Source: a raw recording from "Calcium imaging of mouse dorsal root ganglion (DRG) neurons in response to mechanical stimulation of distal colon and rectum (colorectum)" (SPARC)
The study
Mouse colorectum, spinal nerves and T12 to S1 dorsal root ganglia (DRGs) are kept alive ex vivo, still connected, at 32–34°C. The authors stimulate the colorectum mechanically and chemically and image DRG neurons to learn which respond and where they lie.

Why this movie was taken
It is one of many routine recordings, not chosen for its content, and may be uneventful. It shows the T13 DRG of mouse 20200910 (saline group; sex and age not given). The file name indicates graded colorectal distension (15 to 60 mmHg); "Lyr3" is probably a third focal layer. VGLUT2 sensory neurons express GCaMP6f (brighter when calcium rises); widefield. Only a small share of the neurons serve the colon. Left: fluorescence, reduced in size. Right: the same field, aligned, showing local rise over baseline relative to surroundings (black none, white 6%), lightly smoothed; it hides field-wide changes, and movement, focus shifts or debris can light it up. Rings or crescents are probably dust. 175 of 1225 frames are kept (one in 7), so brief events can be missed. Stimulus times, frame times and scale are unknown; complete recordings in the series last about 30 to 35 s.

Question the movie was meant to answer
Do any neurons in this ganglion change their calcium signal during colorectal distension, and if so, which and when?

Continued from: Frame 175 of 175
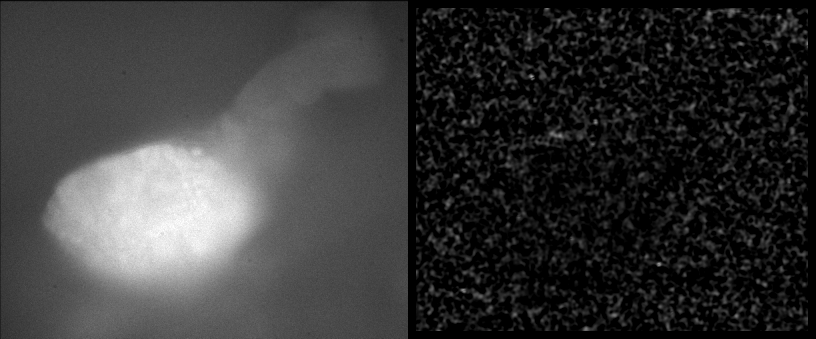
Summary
Colonic afferents turn stretch of the gut wall into spikes; if these reach their somata in the ganglion, calcium enters and GCaMP6f brightens. The VGLUT2 neurons glowed steadily, and none brightened in step with a stimulus. What changed was the position of the ganglion and nerve. The tissue was pulled away from its starting position four times, at about frames 9–31, 41–64, 74–97 and 106–129, by roughly 3, 4, 5 and 6% of the ganglion's shorter diameter. Border bands mark the rests before, between and after these pulls. Two other recordings of this ganglion, at other depths, move identically at the same frames. Related work distended the colorectum in 5 s steps of 15, 30, 45 and 60 mmHg (PMC6513768). The pulls are therefore very probably those four steps, transmitted through the nerve, although no pressure trace comes with the movie. If each hold lasted 5 s, a kept frame is about 0.2 s and the recording about 36 s.

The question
I found no neuron in this layer whose calcium signal followed the four presumed distensions, so I can name no responder. A soma-sized rise of about 1.5% relative to its surroundings, repeated in the last three steps, should have been detected in most of the ganglion's interior away from the dust specks. Weaker, briefer or deeper responses could be missed, as could ones hidden by the moving border. One faint patch inside the ganglion, away from the nerve, rose about 0.7% between frames 98 and 118 and again at 131–135. It spans rest, pull and release, so it is a weak candidate for neuronal calcium but not a distension response. The first focal layer of the same ganglion shows what a response looks like: one soma on the upper margin brightened by 2–3% as the second step began, stayed raised through the third and faded early in the fourth. In the present layer that spot lies under the border band. This T13 ganglion as a whole is therefore probably not insensitive to distension.

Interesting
1. The ganglion itself records the stimulus. Its displacement grew with each step, crept during the holds and recovered slowly after the last, as soft tissue under load would. I am confident of the movement and fairly confident of its cause. Spontaneous gut contraction is less likely, because the related preparation kept nifedipine in the bath (PMC6513768). Test by recording pressure alongside, repeating with the nerve slackened, and inflating a balloon with the afferents blocked by lidocaine.

2. Few or no neurons responded here even at the presumed 60 mmHg. In live mice, removing L5–S1 ganglia abolished pain responses to rectal distension, whereas removing T13–L1 did not (PMC9475039), so sparse T13 recruitment is plausible. Confidence is moderate, since only one depth is in focus. Compare every layer with L6 in the same animal, and label colonic neurons by retrograde tracing.

3. The faint patch near frames 98–118 may be irregular activity in one neuron or slow change in tissue texture. Confidence is low. Repeat without distension, using confocal or two-photon imaging, and finish with nerve stimulation to show which cells can respond.

